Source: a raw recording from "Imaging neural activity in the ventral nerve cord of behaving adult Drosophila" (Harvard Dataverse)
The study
The authors open the dorsal thorax of adult flies to image nerve cord neurons by two-photon microscopy while the tethered fly stands or moves on an air-supported ball.

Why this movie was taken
It is one whole trial of many made to assess the functional properties of the DNa01 descending neuron pair (split-GAL4 SS00731). Nobody chose it for what it shows. Left: x-z cross-section of the neck connective. Cyan is GCaMP6s (calcium), red is tdTomato (activity-independent), white is both. Cyan rising relative to red reports calcium; shifts or changes shared by both suggest tissue motion, which is not corrected. Spots are not individually identified and may include other axons; the fly's left and right are unrecorded. 0.166 µm/px horizontally; vertical is depth, scale unknown, with spots elongated by the optics. Each frame is the mean of 2 scans, smoothed, at fixed contrast. Right: simultaneous infrared side view, one snapshot per frame, so steps and walking direction are not resolved; computed yellow marks pixels that moved during that frame. Black means no video (available 0.7-233.5 s). 350 frames, 0.669 s apart, 0-233.5 s. No air puff detected; no control group.

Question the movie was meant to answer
Does calcium in the labelled axons change over the trial, do the spots change together or separately, and is there any relation to the fly's movement?

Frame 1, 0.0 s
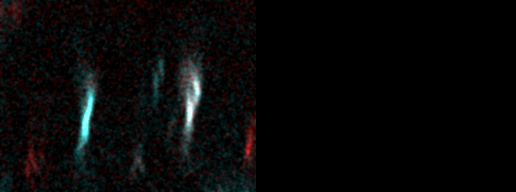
The neck connective carries descending axons from the brain to the leg and wing circuits of the ventral nerve cord, and here it is cut in cross-section. DNa01 neurons are a bilateral pair, with cell bodies in the brain and axons that reach the leg neuromeres of the cord. In other work they are linked to walking and turning, with activity differing between the two sides during turns (PMC12279373). Spikes open voltage-gated calcium channels, and the calcium that enters brightens GCaMP6s, which decays slowly enough to blur rapid firing. tdTomato reports the amount of labelled axon and its position, whatever the activity.

Two prominent profiles, about 18 µm apart, are probably the DNa01 pair, though their identity is unconfirmed. One is dominated by GCaMP6s, while the other carries strong signal from both markers and looks partly split. This could mean higher calcium in the first axon, but unequal expression of the two markers would look the same, so one frame cannot separate activity from baseline. Fainter GCaMP6s-bearing profiles lie between them, and weak, mainly tdTomato profiles lie toward the margins; these may be other axons. Behaviour video has not started, so whether the fly is standing or moving is unknown. The trial will test whether each axon's GCaMP6s changes relative to its own tdTomato, together or separately, and with movement.

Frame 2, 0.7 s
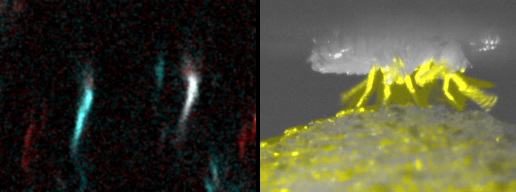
The fly is moving vigorously as the behaviour video begins: several legs and much of the ball's surface moved within this one frame, which fits walking, although leg movement alone can also turn the ball and one snapshot cannot show steps or direction. Walking requires the leg motor circuits in the ventral cord to be active, but whether the DNa01 neurons are helping to drive them cannot be read from this frame.

The two main axons show no clear calcium change. One is still dominated by GCaMP6s, and the other still carries both markers in similar strength. The second axon has lost its split look and become a single slanted streak, but both markers changed shape together and the marginal tdTomato profiles shifted too, so the connective probably moved through the imaging plane. A GCaMP6s-bearing profile now appears deep beside the second axon, perhaps carried into view by the same motion. With no behaviour video at 0.0 s, there is no resting baseline yet.

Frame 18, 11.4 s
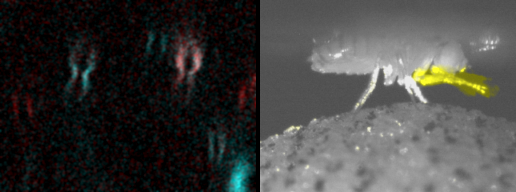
The fly has stopped walking-like movement: the legs and ball kept moving through about 9.4 s, but by 10.7-11.4 s the ball is still and only lifted legs at one end of the body move. These are probably forelegs rubbing in grooming, though one snapshot cannot confirm it.

Calcium probably falls in the second main axon as the ball stops. During the preceding movement this axon becomes slightly GCaMP6s-weighted, at 6.0-7.4 s; its GCaMP6s then drops relative to tdTomato from about 10 s, reaching half that level by 11.4 s. Less firing would let calcium be cleared. The first axon changes less: both of its markers dim together from about 3 s, which motion explains, and its GCaMP6s-to-tdTomato balance declines only modestly, so it is still GCaMP6s-dominated at 11.4 s. A fall in the second alone, near the stop, fits a link to movement that is not equal in the two axons.

Profiles across the connective now look doubled with similar spacing, so tissue probably shifted between the two averaged scans; the "split" at 0.0 s was probably the same effect. Doubling dims both markers but should spare their ratio. The bright, deep GCaMP6s profile was probably carried into view as the connective rose, although calcium could contribute.

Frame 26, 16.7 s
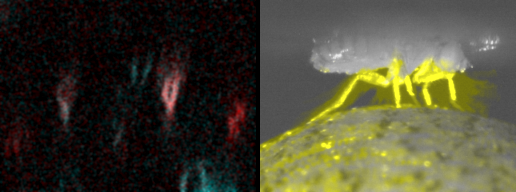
The fly passes through a brief rest before moving vigorously again, which gives the trial its first quiet baseline. The lifted legs come down, the fly stands still on a still ball at 12.7-14.7 s, and its legs and the ball are moving again from 15.4 s.

Calcium probably declines in both main axons, and the second turns first. The second's GCaMP6s is weakest relative to tdTomato at 14.0-15.4 s, about half its 11.4 s level, and partly recovers by 16.1-16.7 s while staying tdTomato-weighted. So the 11.4 s state was not yet its low point. The first goes from GCaMP6s-dominated at 11.4 s to near even at 13.4-14.7 s, then tdTomato-weighted at 16.1-16.7 s, a roughly threefold fall that reaches its lowest point after movement has resumed. Renewed firing would explain the second's early recovery; reduced firing followed by slow clearance would explain the first's continued fall, but one bout cannot establish a link.

Meanwhile all profiles shift about 5 µm sideways together at 16.1 s, so the connective moved with the fly's exertion. Shared motion dims both markers but does not explain why the balance of one axon rises while the other's falls.

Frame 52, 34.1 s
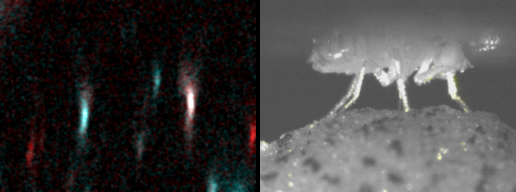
Calcium probably rises in both main axons during a sustained bout of movement. By 19.4 s, GCaMP6s dominates the first axon again, and it stays strong through 28.8 s. The second changes from tdTomato-weighted to nearly even by 18.7 s, dips briefly at 21-22 s while the fly keeps moving, and is even again by 24 s. The marginal profiles remain tdTomato-dominated, which argues against a general change in detection. More firing in both axons would explain the rise, so the first axon also recovers, only a second or two later than the second.

Vigorous leg and ball movement, probably walking, lasts through 33.5 s with a brief slowing of the ball at 28.8 s; at 34.1 s the fly stands nearly still. The second axon already shows somewhat more tdTomato from 32.8 s, before the stop, and the first has slowly lost part of its GCaMP6s since about 29 s but remains GCaMP6s-rich. Falling activity while movement continues keeps the link to movement loose. The connective's shifts, including wide doubling at 31.4 s, affect brightness more than marker ratio; the single, brighter profiles at rest therefore need not mean more calcium.

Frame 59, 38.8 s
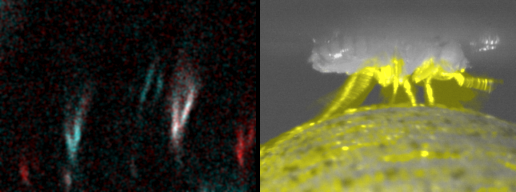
The fly moves in short bursts rather than settling. Strong leg and ball movement at 34.8 s gives way to mainly leg adjustment at 35.5-36.1 s over an almost still ball, and vigorous, probably walking movement returns by 37.5 s and continues at 38.8 s.

Calcium changes little across these switches. The first axon stays GCaMP6s-dominated, so the expected fall with stillness does not appear; a pause this short may be outlasted by indicator decay or by continued firing. The second axon remains slightly tdTomato-weighted through 36.1 s and looks more even by 38.1-38.8 s. Calcium may be rising modestly with movement, but the shift is barely beyond frame-to-frame variation. The first axon shows no matching rise.

At 37.5 s the connective moves about 5-6 µm sideways between scans, doubling both axons. Both copies of each axon keep a similar marker mix, which supports using the ratio despite motion. The dimmer first axon at 38.8 s is likewise probably smeared rather than less active.

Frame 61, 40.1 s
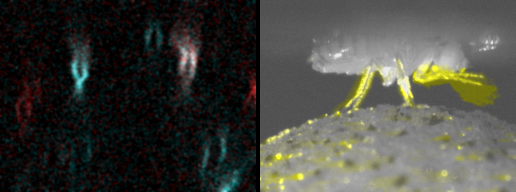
The fly changes from probable walking to moving lifted legs at one end of its body. Ball movement has weakened by 39.5 s while several legs still move; by 40.1 s the supporting legs make only small movements and the lifted pair sweeps clear of the ball. These are probably forelegs beginning to groom, as suggested at 11.4 s, though rubbing is not resolved.

Calcium shows no clear change in either main axon. The first stays GCaMP6s-dominated, and the second stays near-even or slightly tdTomato-weighted, less so than in the similar posture at 11.4 s. Then the ball had already been still for about a second, whereas here it has only just slowed, so indicator decay from the preceding movement may account for the difference; the comparison does not show that the same behaviour comes with different firing.

The connective rises as the behaviour changes: both main axons and the marginal tdTomato profiles move up together, and deep GCaMP6s-bearing profiles come into view below the second axon. Their reappearance strengthens the earlier interpretation that motion, rather than sudden activity, reveals them.

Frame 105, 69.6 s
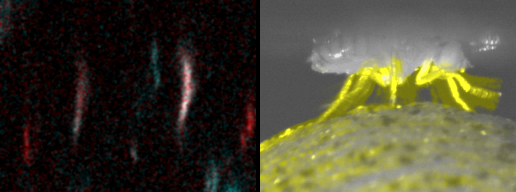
Calcium probably falls in both axons when the fly stops walking and returns when it moves, over two cycles. Both falls begin while only the forelegs move over a still ball, at 40.8-42.8 s and 58.2-60.2 s, probably in grooming, and continue as the fly stands still at 43.5-47.5 s and 60.9-66.9 s. The second axon loses about two thirds of its GCaMP6s relative to tdTomato each time; the first goes from GCaMP6s-dominated to tdTomato-weighted, a fall of at least fourfold. The steady decline through both leg movement and standing fits reduced firing and slow indicator decay, so the intermediate signal at 59.5 s needs no firing during grooming. The marginal profiles stay tdTomato-dominated throughout, so a general detection change is unlikely.

The axons recover at different times. After movement resumes at 48.2 s, the second rises from 48.8 s but the first only from about 51.5 s; after 67.6 s, the second again leads, by about 0.7 s. At 69.6 s the second is nearly even while the first is still tdTomato-weighted. This supports partly separate recruitment, as at 16.7 s.

These falls make slow decay a plausible reason none was seen in the brief pause near 36 s. The repetition strengthens the link to movement but cannot show that firing causes it.

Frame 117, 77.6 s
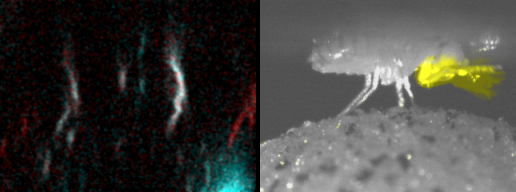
Calcium probably rises in the first axon while the fly is already moving, then falls before it stops. The first is tdTomato-weighted at 69.6 s and GCaMP6s-weighted by 70.9 s, a doubling relative to tdTomato, and stays so through 74.9 s. The second axon, which began recovering earlier, changes more gradually, from slightly tdTomato-weighted to even or slightly GCaMP6s-weighted by 75.6-77.6 s. Firing that increases at different times in the two axons would explain this and supports the separate recruitment suggested earlier. Marginal profiles remain tdTomato-dominated.

Vigorous leg and ball movement, probably walking, lasts through 76.3 s. By 77.6 s the ball is still and only the lifted forelegs move, probably grooming. The first axon has been losing GCaMP6s since about 75 s, during walking, and is near even at 77.6 s, whereas the second keeps its GCaMP6s. The decline over several frames makes a smeared profile an unlikely cause, so the two axons probably also decline separately.

Both axons share a curved shape at 77.6 s, so the connective shifted during scanning. The deep GCaMP6s signal disappears when the axons sit low at 70.9 s and returns when they rise, again favouring motion, though calcium could add to its brightness.

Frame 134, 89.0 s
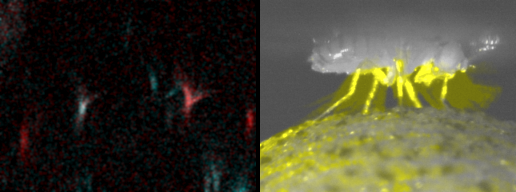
Calcium probably falls in both main axons while the fly is still moving its lifted forelegs, so this movement, probably grooming, does not keep it high. Over about 5 s the second axon goes from about even at 77.6 s to tdTomato-dominated at 81.6-83.0 s, a threefold fall relative to tdTomato, and the first also becomes tdTomato-weighted. This is about as fast as in the earlier standing rests. Both stay low as the forelegs come down and the fly stands still at 85.6-87.0 s. A narrow profile between them keeps its GCaMP6s, so lost green-channel detection is an unlikely cause. A fall over several seconds fits reduced firing plus slow indicator decay.

Vigorous leg and ball movement, probably walking, resumes at 87.6 s. The first axon rises steadily from that frame and is near even or slightly GCaMP6s-weighted by 89.0 s, while the second remains tdTomato-dominated. The rise over three successive frames makes earlier recruitment of the first axon probable this time, the reverse of the order in the three earlier bouts that followed a rest. Both axons share a forked shape at 89.0 s, so the fork is tissue motion, not branching.

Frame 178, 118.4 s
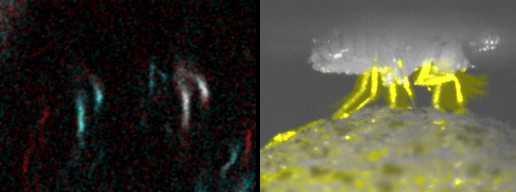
Calcium probably rises in the first axon seconds before the second as the fly walks again, and both then fluctuate through a mostly active half-minute. The first is already clearly GCaMP6s-weighted at 90.3 s, when the second is still tdTomato-dominated; the second recovers only at 91.0-93.0 s, to an even mix. The first then dips to near even at 95.7-97.0 s and again at 99.7-100.4 s while the fly is mostly moving, before becoming GCaMP6s-dominated by about 106-108 s. The second stays near even, with small falls around 100 and 111-112 s. The marginal profiles remain tdTomato-dominated. This fourth recovery from rest strengthens the link to movement, but the first axon's dips show that its calcium does not simply follow being in motion; changing turns could do this, though direction is unresolved.

A short pause has a modest effect. From 109.0 to 110.4 s the ball is still while the forelegs move and then stop, probably after brief grooming, and the first loses about half its GCaMP6s before both axons recover by 113.7-114.4 s. Continued firing or slow indicator decay could hold calcium up across such short stops.

At 118.4 s, tissue motion doubles both axons, but each axon's two copies keep a similar marker mix.

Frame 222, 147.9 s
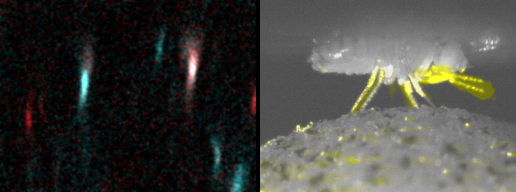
Calcium probably falls in both main axons when the fly rests and recovers after it moves again, a fifth such cycle. The fly stands still from 133.1 to 142.5 s. At 133.1 s the first axon keeps its GCaMP6s and the second is tdTomato-weighted; by 137.8 s the first is close to even and the second strongly tdTomato-dominated, and the second keeps falling to its lowest level so far at 142.5 s. This gradual loss fits reduced firing followed by calcium clearance and slow indicator decay.

Movement restarts at 143.2 s. In that first moving frame the second axon is still at its low level, as expected if calcium and its indicator need time to build up. Both then climb over the next 3 s. By 147.9 s GCaMP6s dominates the first again, while the second has recovered only to a slightly tdTomato-weighted mix; mainly the forelegs move in this frame.

The axons also separate within continuous movement. From 121.8 to about 127 s the second is tdTomato-weighted, having lost about half its GCaMP6s, while the first stays GCaMP6s-dominated; the second returns to even by 129-130.5 s. This supports partly separate activity. Additional profiles appear between the axons as the connective drops at 137.8 s, but the steady trend makes altered sampling a minor concern.

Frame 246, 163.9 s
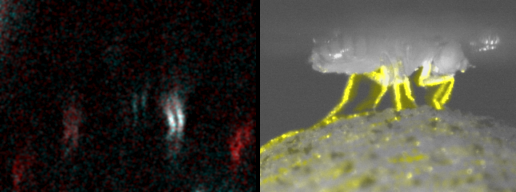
Calcium probably moves in opposite directions in the two main axons, the clearest separation so far. The first falls from GCaMP6s-dominated at 148.5 s to near even at 150.5 s, while the fly moves vigorously, and is tdTomato-weighted from 152.5 s onward, a fivefold loss by 156 s. The second goes from tdTomato-weighted to about even by 149.9-152.5 s. The connective lies in nearly the same place at 147.9, 153.2 and 155.9 s, making altered sampling or a shared detection change unlikely.

The fly then stands still from 153.9 to 160.6 s, and the second axon keeps nearly all its GCaMP6s. In earlier rests of this length it lost about two thirds or more, so slow indicator decay cannot explain this; continued firing in the second axon while the fly stands is the more likely cause. In electrode recordings the related steering neuron DNa02 still fires to one-sided odour drive in flies that are not walking (PMC12279373), so a one-sided drive without walking is possible here too.

Vigorous, probably walking movement at 161.2 and 163.9 s leaves the first low and the second near even, with both copies of each doubled axon agreeing. Unequal firing of the pair would explain this. Elsewhere such asymmetry accompanies turning, but walking direction is unresolved here.

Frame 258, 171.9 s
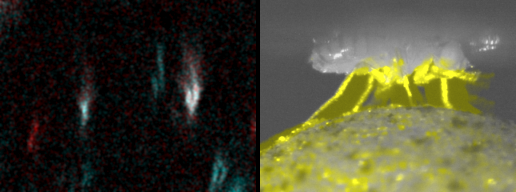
Calcium probably recovers in the first axon while the fly keeps moving, ending the split in which it was low and the second was not. The first is tdTomato-weighted at 163.9 s, near even at 165.3 s and GCaMP6s-weighted by 166.6-167.9 s. It remains near even or GCaMP6s-weighted through 171.9 s. The second stays close to even, without a matching rise, and the marginal profiles stay tdTomato-dominated. Renewed firing in the first axon alone would explain this and supports separate recruitment.

The connective rises as the recovery begins, so sampling could contribute. At 169.3 s, however, motion doubles the first axon, and both copies are GCaMP6s-weighted, including one at about its 163.9 s depth. The deep GCaMP6s profiles below the second axon again appear with the upward shift.

Legs and ball move through nearly all of this interval, probably in walking, though at 165.9 s the ball slows almost to a stop and mainly the hind legs stir. Movement had begun at 161.2 s, so the rise came more than 3 s into the bout and continued through that slowing. Movement alone does not set this axon's calcium; a change in turning could, but direction is unresolved.

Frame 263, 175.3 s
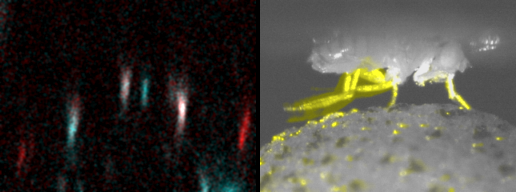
Calcium probably stays raised in both main axons as probable walking breaks up, with an early fall in the second. The first axon remains GCaMP6s-weighted throughout. The second is even or slightly GCaMP6s-weighted at 172.6-174.0 s, then slightly tdTomato-weighted at 174.6-175.3 s. Both of its doubled copies show this at 174.6 s, but the change is small so far. Reduced firing with slow decay could explain it, as in earlier rests.

The ball slows at 172.6 s and moves more at 173.3-174.6 s. From 174.6 s the fly stretches legs out behind it and sweeps them, and by 175.3 s the ball is almost still. These legs belong to the rear pair, beneath the long abdomen and at the opposite end from the legs that rubbed at 11.4 and 77.6 s, so this is probably hind-leg grooming, a different motor pattern from the earlier foreleg rubbing.

The connective drops and shifts sideways with this posture change. At 174.6 s the narrow GCaMP6s profile appears twice, but a mixed-marker profile beside it only once, so motion probably brought that one into view.

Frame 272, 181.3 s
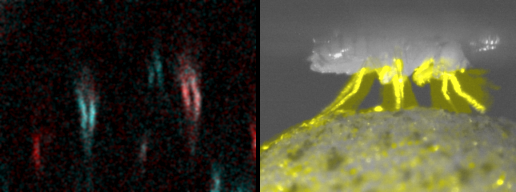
Calcium probably falls in both main axons during probable hind-leg grooming, then recovers first in the first axon as vigorous movement returns. The second axon goes from slightly tdTomato-weighted at 175.3 s to clearly tdTomato-dominated by 178.0-179.3 s, which supports the early fall suspected in the previous note. The first fades to near even by 177.3-179.3 s. The hind legs keep sweeping behind the body over a still ball through 178.6 s, so this again fits reduced firing and slow indicator decay, as during foreleg movement at 78-83 s.

The legs come down by 179.3 s, as the ball begins to move, and by 180.6 s legs and ball move strongly, probably in walking. The first axon rises from 180.0 s, is GCaMP6s-weighted by 180.6 s and remains so at 181.3 s. The second is still tdTomato-dominated at 180.6 s and only begins to recover at 181.3 s. Tissue motion doubles both axons at 181.3 s, but each axon's copies agree, and the narrow profile between them keeps its GCaMP6s. Renewed firing in the first axon before the second would explain this, as at 89.0 s; turning could produce such asymmetry, but direction is unresolved.

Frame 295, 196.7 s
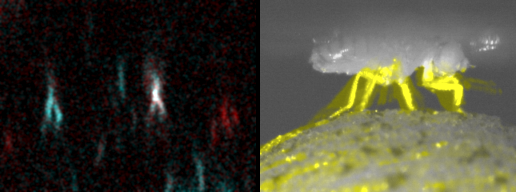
Calcium probably rises in the second axon in two steps while the first stays high, so the pair becomes jointly raised after the split at 180.6-181.3 s. The second recovers quickly to a slightly tdTomato-weighted mix by 182.0-183.3 s, within about 3 s of the bout's onset. It then dips again, to clearly tdTomato-weighted at 185.3-187.3 s, and returns to even or slightly GCaMP6s-weighted from 189.3 s onward. The first remains GCaMP6s-dominated throughout, and the marginal profiles stay tdTomato-dominated, so the dip is not a shared detection change. Delayed firing in the second axon, then a brief drop and renewed firing, would explain this.

The fly probably walks through most of this interval, but the ball slows briefly at 182.6, 185.3 and 187.3 s. The second axon's dip overlaps the last two slowings, whereas the first does not dip with them. Movement is also weaker at 191.3 s, when both are raised, so calcium does not follow momentary vigour. A change in turning could recruit the second axon, but direction is unresolved.

Sharper profiles at 191.3-194.0 s exaggerate brightness, but at 196.7 s, with the axons forked by motion and the connective shifted about 5 µm, the second keeps its near-even mix.

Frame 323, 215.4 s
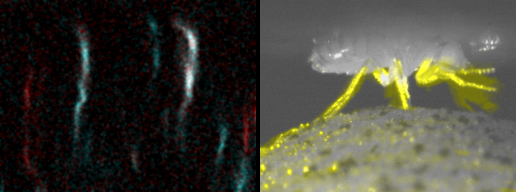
Calcium probably dips in the second axon and returns within one bout of vigorous, probably walking movement, while the first stays high. The second goes from near even at 196.7 s to tdTomato-weighted at 198.7-201.4 s, partly recovers at 202.0-202.7 s, dips again at 203.4-204.0 s, and is back to even by 205.4 s. The first remains GCaMP6s-weighted through both dips, and both copies of each doubled axon agree at 200.0 s, so motion or a shared detection change is an unlikely cause. Brief drops in the second axon's firing would explain them, again supporting separate recruitment; a change in turning is one possible reason, but direction is unresolved.

The bout then becomes uneven: the ball nearly stops at 207.4 s, moves again from 208.1 s, slows at 210.1 s and is vigorous at 210.7-214.1 s. By 215.4 s it moves only weakly while the fly stretches and sweeps its forelegs, perhaps beginning to groom. The second axon has a shallow fall at 207.4-208.1 s and is otherwise near even or slightly GCaMP6s-weighted by 214-215 s. The first loses about a third of its GCaMP6s relative to tdTomato after about 207 s but still favours GCaMP6s. Carry-over from recent movement could keep both raised, as in earlier short pauses.

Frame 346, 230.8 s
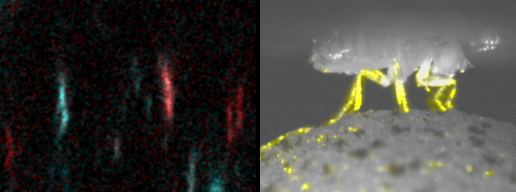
Calcium probably falls in both main axons as the fly rests, then recovers in the first alone when movement restarts. The fly stands still on a still ball from 217.4 to 226.1 s. The second axon goes from near even to tdTomato-dominated by 223.5 s, and the first from GCaMP6s-weighted to slightly tdTomato-weighted; the second is lower still by 226.1 s. The connective lies in nearly the same place at 218.1 and 223.5 s, and the narrow profile keeps its GCaMP6s, so reduced firing followed by slow indicator decay explains this better than altered sampling.

A short burst of leg and ball movement breaks the rest at 226.8-227.5 s, and the first axon rises with it, becoming GCaMP6s-weighted by 227.5 s. It holds that level while the fly is nearly still again at 228.1-228.8 s, and climbs further, to GCaMP6s-dominated, with a second burst at 229.5-230.1 s. The second stays tdTomato-dominated through both bursts, edging up only at 230.1-230.8 s. The first axon's earlier recovery, as at 89.0 and 180.6 s, supports separate recruitment. Its rise coincides with the burst to within a frame, so whether firing precedes leg movement is unresolved.

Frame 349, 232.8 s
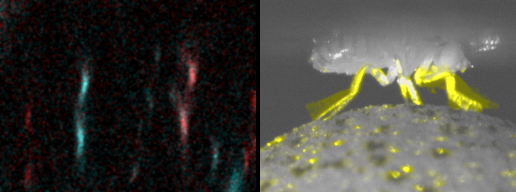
Calcium stays high in the first axon and begins to rise in the second during another short burst of movement. The first remains GCaMP6s-dominated throughout. The second is still tdTomato-dominated at 231.5 s, then more mixed at 232.2-232.8 s, though still tdTomato-weighted; its GCaMP6s gains over a third relative to tdTomato, which exceeds frame-to-frame variation. Delayed firing in the second axon would explain this, as in the bout after 180 s: the bursts began at 226.8 s and had already raised the first axon.

Legs and ball move strongly at 231.5 s, probably in walking; by 232.2-232.8 s several legs still sweep while the ball moves only weakly. The connective shifts about 3 µm sideways, and its motion doubles both axons at 231.5 and 232.8 s; both copies of the first stay GCaMP6s-dominated, so the difference between axons is probably not a sampling artefact. This supports separate recruitment around movement onset, but unresolved walking direction leaves any role in turning untested.

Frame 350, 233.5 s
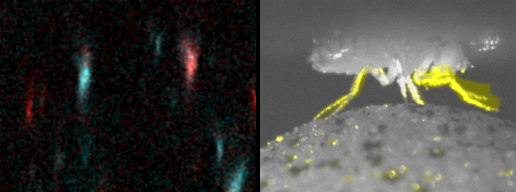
The pair ends the trial split: calcium stays high in the first axon and low in the second while the legs still move. The first remains GCaMP6s-dominated and the second tdTomato-dominated, although the second keeps most of the partial rise seen at 232.2-232.8 s and stands about one and a half times above its resting level, so it was probably starting to recover. Each axon's two copies merge into one profile as the tissue steadies, which brightens both markers without implying more calcium. The fly sweeps mainly the legs at one end of its body, and the ball moves only weakly, so the burst has not become sustained walking.

Across the trial, calcium in both axons probably fell during longer rests and usually recovered around renewed movement, often seconds apart and sometimes in opposite directions. Partly separate firing, blurred by slow indicator decay, explains this best. The link to movement is correlational and loose from moment to moment, a role in turning is untested, and the axons' identity as the DNa01 pair remains unconfirmed.

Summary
Descending axons carry brain commands through the neck to the ventral nerve cord's leg circuits. Firing admits calcium, which brightens GCaMP6s relative to tdTomato, with slow decay. Two main axons, probably the DNa01 pair, fluctuated throughout as the fly alternated between probable walking, probable grooming and standing.

Calcium probably fell in both around the rests at 13-15, 43-48, 61-67, 86-87, 133-142 and 217-226 s, by roughly two- to fivefold relative to tdTomato over several seconds. Recovery usually accompanied renewed movement, sometimes seconds later in one axon. They also separated: the second dipped at 122-127 s while the first stayed high; from 150 to 164 s the first fell while the second stayed near even, and the first recovered by 166.6 s. At 180.6 s the first was high and the second low; the second largely recovered by 182-183 s, dipped again near 186 s and was even by about 190 s. The trial ended split again. The connective shifted repeatedly, doubling profiles and altering brightness, but copies of the same axon generally kept similar marker ratios.

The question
Largely answered for movement. GCaMP6s-to-tdTomato balance changes in both main axons, and in each it follows the preceding few seconds of ball movement (correlation about 0.75, above 0.5 for no time-shifted alignment). Steadily tdTomato-dominated marginal profiles argue against a general detection change. In three other flies of this line recorded the same way, the balance also fell within seconds of the ball stopping.

The axons change together in most rests but separately at 122-127, 150-164, 180.6 and 198-204 s. The link is not fixed: the second axon kept its GCaMP6s through standing at 154-160.6 s, the first dipped during movement at 96-100 s, and short pauses changed little. Uncorrected motion, indicator decay, unresolved walking direction and uncertain identities prevent a causal or turning-specific answer.

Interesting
1. The leading axon alternated between bouts: the second recovered first after 15.4, 48.2 and 67.6 s, the first after 87.6, 179.3 and 226.8 s. This fits a side-biased start, such as a turn, better than one axon being always more sensitive. Confidence is moderate for the order, low for its cause. Faster imaging with ball tracking, across flies, could test whether the leader matches turn direction.

2. The second axon kept its calcium through nearly 7 s of standing (154-160.6 s) while the first was low, though in other rests this long it lost at least half. Slow decay cannot explain this, so it probably kept firing without walking, perhaps from one-sided drive; the related neuron DNa02 responds to one-sided odour in stationary flies (PMC12279373). Confidence is moderate. Recording voltage during rests would test it.

3. Both axons lost calcium during probable foreleg grooming at 77.6-83.0 s and hind-leg grooming at 175.3-179.3 s, about as fast as during standing, so leg movement alone may not recruit them. Confidence is moderate for the fall, lower for its cause, because decay after walking is mixed in. Prolonged grooming, evoked by dust and filmed at high speed, would separate these.

4. A narrow profile between the axons kept its GCaMP6s while both fell (81.6-83.0, 223.5 s). It could be another neuron with steady activity, or simply one with high GCaMP6s and little tdTomato. Confidence is low about which. Tracing its anatomy and silencing activity while measuring its ratio would help.

